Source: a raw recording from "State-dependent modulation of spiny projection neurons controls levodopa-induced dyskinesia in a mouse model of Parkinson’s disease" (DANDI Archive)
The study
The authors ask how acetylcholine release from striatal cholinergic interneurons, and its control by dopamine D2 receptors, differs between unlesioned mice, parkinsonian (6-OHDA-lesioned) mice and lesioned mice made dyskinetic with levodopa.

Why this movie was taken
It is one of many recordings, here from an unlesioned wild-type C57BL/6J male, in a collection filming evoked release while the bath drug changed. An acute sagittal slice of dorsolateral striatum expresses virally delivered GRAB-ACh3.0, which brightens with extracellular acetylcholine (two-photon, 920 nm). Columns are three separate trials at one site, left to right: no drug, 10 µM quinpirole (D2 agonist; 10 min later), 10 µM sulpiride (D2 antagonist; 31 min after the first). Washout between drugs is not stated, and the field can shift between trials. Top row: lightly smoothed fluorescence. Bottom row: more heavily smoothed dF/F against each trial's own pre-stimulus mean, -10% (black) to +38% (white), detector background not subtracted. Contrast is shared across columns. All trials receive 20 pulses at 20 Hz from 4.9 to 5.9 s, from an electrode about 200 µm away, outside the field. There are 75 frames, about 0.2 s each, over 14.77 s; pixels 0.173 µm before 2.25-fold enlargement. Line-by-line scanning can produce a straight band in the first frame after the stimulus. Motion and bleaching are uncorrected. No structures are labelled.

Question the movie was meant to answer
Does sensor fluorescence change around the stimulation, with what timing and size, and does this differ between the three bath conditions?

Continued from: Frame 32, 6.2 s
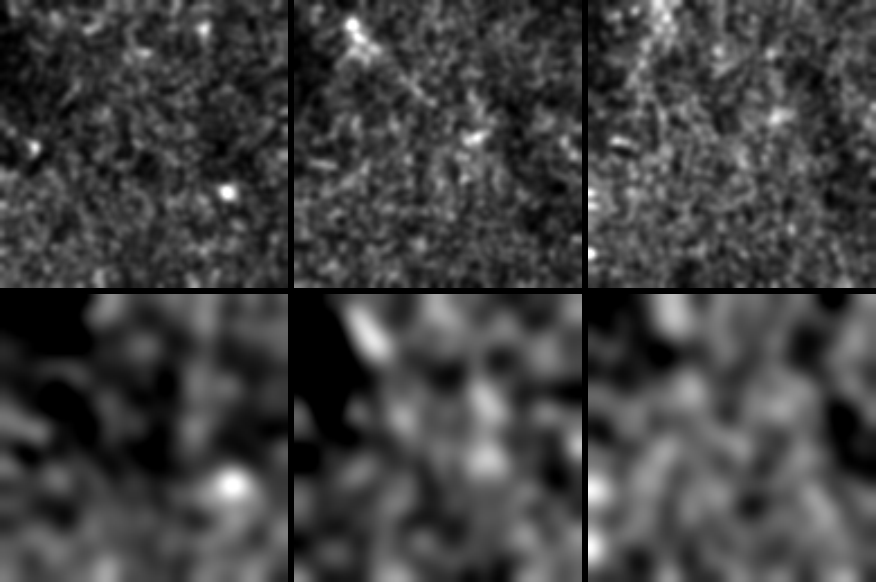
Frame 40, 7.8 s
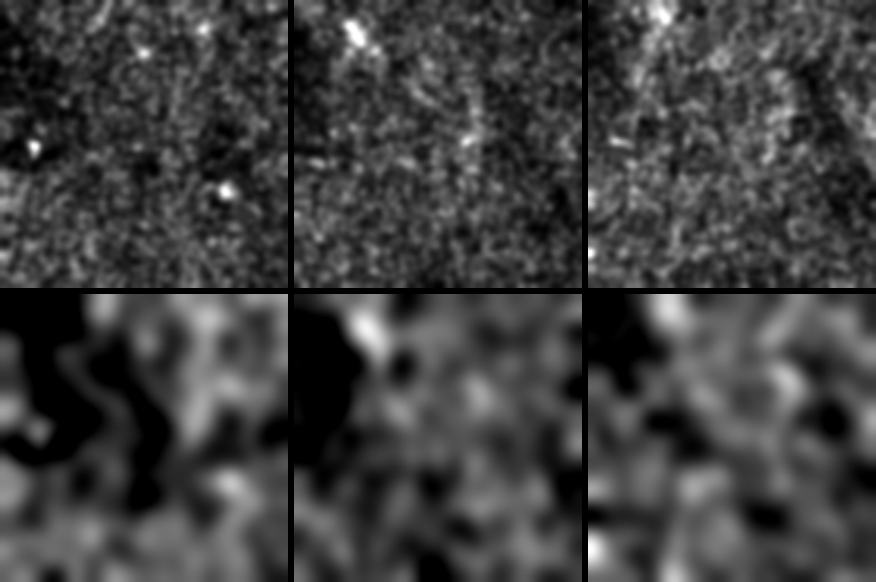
Acetylcholine is now clearing in the sulpiride trial, slowly and without a sharp end. The broad excess holds at about 6–7% through 7.2 s and is patchier by 7.8 s, though still near 4% on average and well above this trial's resting fluctuation. With the pulses over for almost two seconds, sensor unbinding could explain the early tail; lingering release from disinhibited axons, or drift, may contribute to the rest. A sharp focus at 7.0 s fades by 7.2 s and is not good evidence of a lone release event.

Without drug, the neuropil splits into lasting dips on one side and mild gains on the other. A dopamine-driven interneuron pause should lower acetylcholine broadly, so the tissue shift that began during the train is more likely. The same corner stays dark in all three trials.

Under quinpirole, the bright patch remains raised beside that dark corner while the mid-field process comes and goes. This strengthens the movement reading, and no delayed release is apparent.

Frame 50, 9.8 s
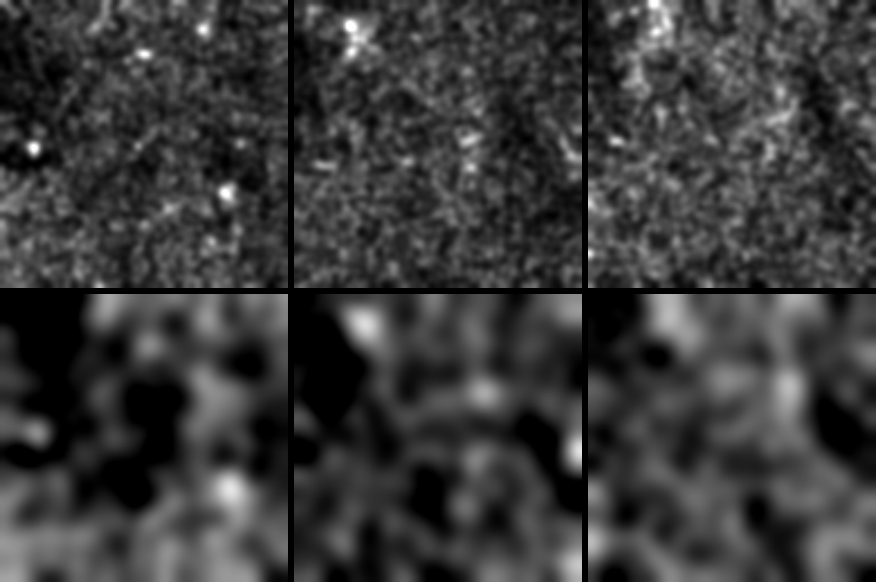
Acetylcholine is now close to rest without drug and under quinpirole, and more than two seconds after the train no delayed release appears. With D2 receptors blocked, the neuropil still carries a faint, broad excess, near 5% through 8.8 s and about 3% and patchier by 9.8 s. Sensor unbinding alone should be largely complete, so slow clearance, lingering release or drift may contribute; lasting gains of similar size elsewhere make drift hard to exclude.

Without drug, the dips and the raised lower punctum hold their sides of the field. Under quinpirole, the bright patch stays raised against the dark corner. Such fixed pairs, tied to anatomy, suggest displaced or defocused tissue rather than pooled acetylcholine. Sparse sensor alone would not keep that corner below its own baseline; movement probably does. A dopamine-driven pause would not explain such local boundaries.

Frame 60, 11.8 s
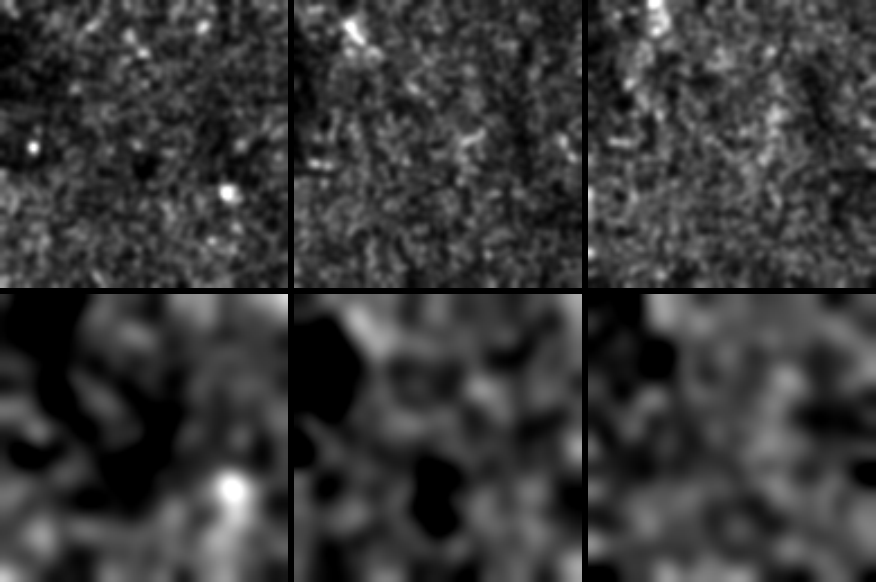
Acetylcholine appears to be settling, with no delayed release in any condition four to six seconds after the pulses. With D2 receptors blocked, the faint mean excess keeps fading, from nearly 3% around 9.8 s to between 1 and 2% by 11.8 s. A slow clearance tail would do this, but so would drift. The part that stays tied to anatomy, a weak ridge along the middle of the neuropil that comes and goes beside the same dark band, is better explained by displaced or defocused sensor-bearing processes, because acetylcholine awaiting clearance should spread more evenly.

Without drug, the lower punctum stays in place, flickering in strength, while the central dips persist. A lone release site could brighten membrane locally, but this compact standing structure more probably moved into focus. A dopamine-driven pause would be expected to be briefer and broader than these dips. Under quinpirole, the bright patch and dark corner remain paired, again suggesting displacement.

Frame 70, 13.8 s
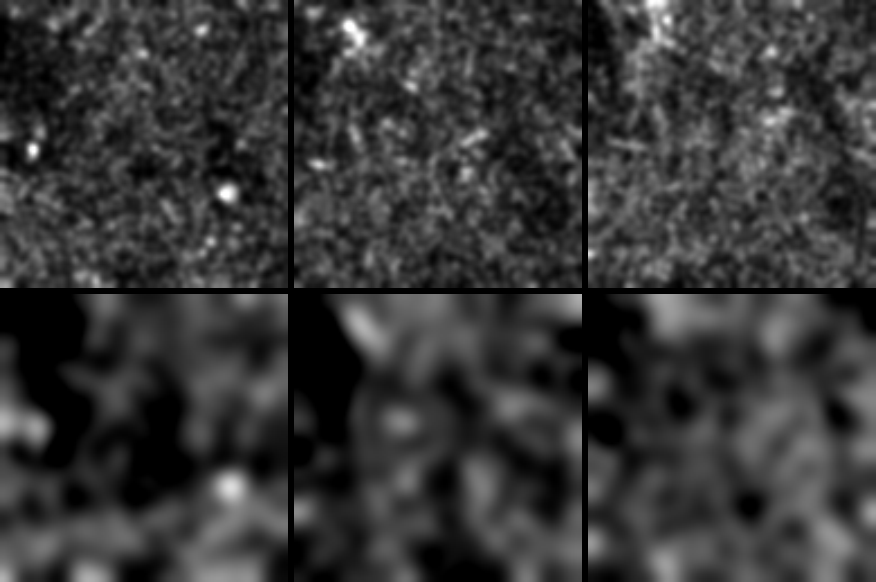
Acetylcholine remains settled near rest, with no late or rebound release in any condition up to about eight seconds after the train. With D2 receptors blocked, the neuropil keeps a faint, shifting excess of only about 1–2%, little different from 11.8 s. Acetylcholinesterase should have emptied a lingering pool by now, so this plateau is probably drift or defocus, though slightly raised tonic release cannot be excluded.

Fixed anatomy supports the movement reading. Under sulpiride, as under quinpirole, the bright patch still sits raised against the dark corner. Without drug, the lower punctum waxes and wanes in place while the central dips persist.

The convincing acetylcholine signal is therefore the early one: a large, brief burst without drug, a smaller and later rise under quinpirole, and a large, prolonged response under sulpiride. That fits endogenous dopamine shortening evoked release through D2 receptors, and quinpirole weakening it from the first pulses, but single trials and uncorrected movement leave this provisional.

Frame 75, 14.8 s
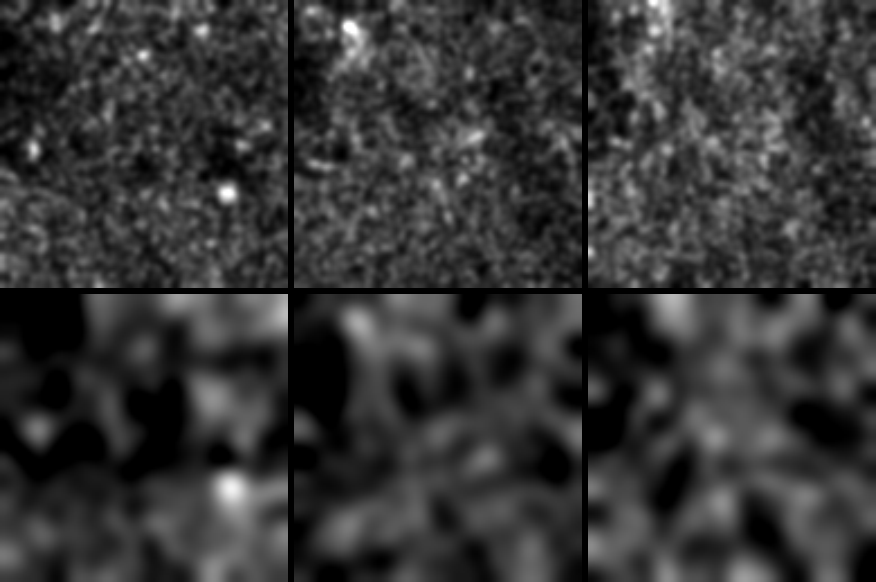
Acetylcholine stays near rest to the end of the recording, almost nine seconds after the train, with no late release in any condition. With D2 receptors blocked, the neuropil's faint excess is broad at 14.0 s but patchier by 14.8 s, with dips opening between the raised areas. Raised tonic release should be steadier than this, so noise and drift remain the better explanation.

Without drug, the lower punctum dims at 14.6 s and recovers by 14.8 s, its dF/F peak following. A standing structure slipping through focus would do that more readily than a release site. The dark corner persists in all three trials, so the tissue never returned to its pre-stimulus position.

The strong sulpiride response shows that release could recover after quinpirole, but with washout unstated, antagonism cannot be separated from removal of quinpirole.

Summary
Striatal cholinergic axons release acetylcholine, acetylcholinesterase clears it, and D2 receptors on the interneurons restrain release; GRAB-ACh3.0 on nearby membranes reports the balance. From 0 to 4.8 s the neuropil rested in all three trials, with flicker but no convincing spontaneous transient. At 5.0 s, just after the pulses began, acetylcholine rose broadly without drug and under sulpiride (both about 16–17% mean dF/F), but by only about 5% under quinpirole. At 5.2 s the no-drug signal had halved to 9%, quinpirole's had climbed to its 9% peak, and sulpiride's held near 19%. By 5.8 s, with pulses continuing, they were about 1, 4 and 10%. Sulpiride left a broad tail, near 6% at 7 s, 3% at 10 s and 1% at the end. No delayed release followed. Starting about 5.2–5.4 s and complete by about 6 s, the tissue shifted in all three trials and did not return, leaving lasting local dips and gains. The likely picture is that released dopamine shortens acetylcholine release, quinpirole weakens it from the first pulses, and sulpiride prolongs it.

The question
Yes for timing and size; partly for the drug effect. Sensor fluorescence clearly changes with stimulation: frames at 4.8 and 5.0 s bracket the onset to within about 0.2 s. Without drug the rise is large but brief; under sulpiride it starts equally high but lasts longer; under quinpirole it is about half the no-drug peak, slightly later, and still many times the baseline fluctuation. From 5.4 to 5.8 s quinpirole's signal exceeds the no-drug one, so the agonist mainly removes the opening burst. Display saturation touches only a few percent of the field, but unsubtracted background probably shrinks dF/F, and 0.2 s frames blur the kinetics. A companion recording from another unlesioned mouse, without this large structural shift, shows the same ordering and late quinpirole peak. Still, one trial per drug here, fixed order and unstated washout mean the differences suggest D2 control without proving it or separating sulpiride's action from quinpirole's removal. The late tail may include drift.

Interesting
First, sulpiride prolonged the response without raising its onset, perhaps because endogenous dopamine engages D2 receptors only after the first pulses. In a companion dopamine-lesioned slice without drug, the response was likewise sustained, as this idea predicts. Moderate confidence. Compare single pulses with trains, using faster imaging, sulpiride without prior quinpirole, and simultaneous dopamine sensing.

Second, acetylcholine declined before the train ended even with D2 receptors blocked: sulpiride's signal was falling by 5.4–5.6 s. Vesicle depletion, M2/M4 autoinhibition or incomplete blockade could cause this; the lesioned slice declined similarly, which makes incomplete blockade less likely to be the whole cause. The decline is clear, the mechanism unknown. Vary pulse number and frequency, and test selective M2/M4 antagonists, first checking that they spare the muscarinic-based sensor.

Third, the tissue moved during stimulation in every trial, about 0.3 µm sideways and probably in depth. This explains the no-drug central dips, the lower punctum that emerged at 5.6 s and the shared dark corner better than altered acetylcholine does. The movement is clear; its cause, such as activity-driven swelling or electrode force, is unknown. The field-wide rise came first, and the drug differences remain in areas that changed little. Repeat without pulses and with tetrodotoxin, alongside a structural marker and a ligand-insensitive sensor.

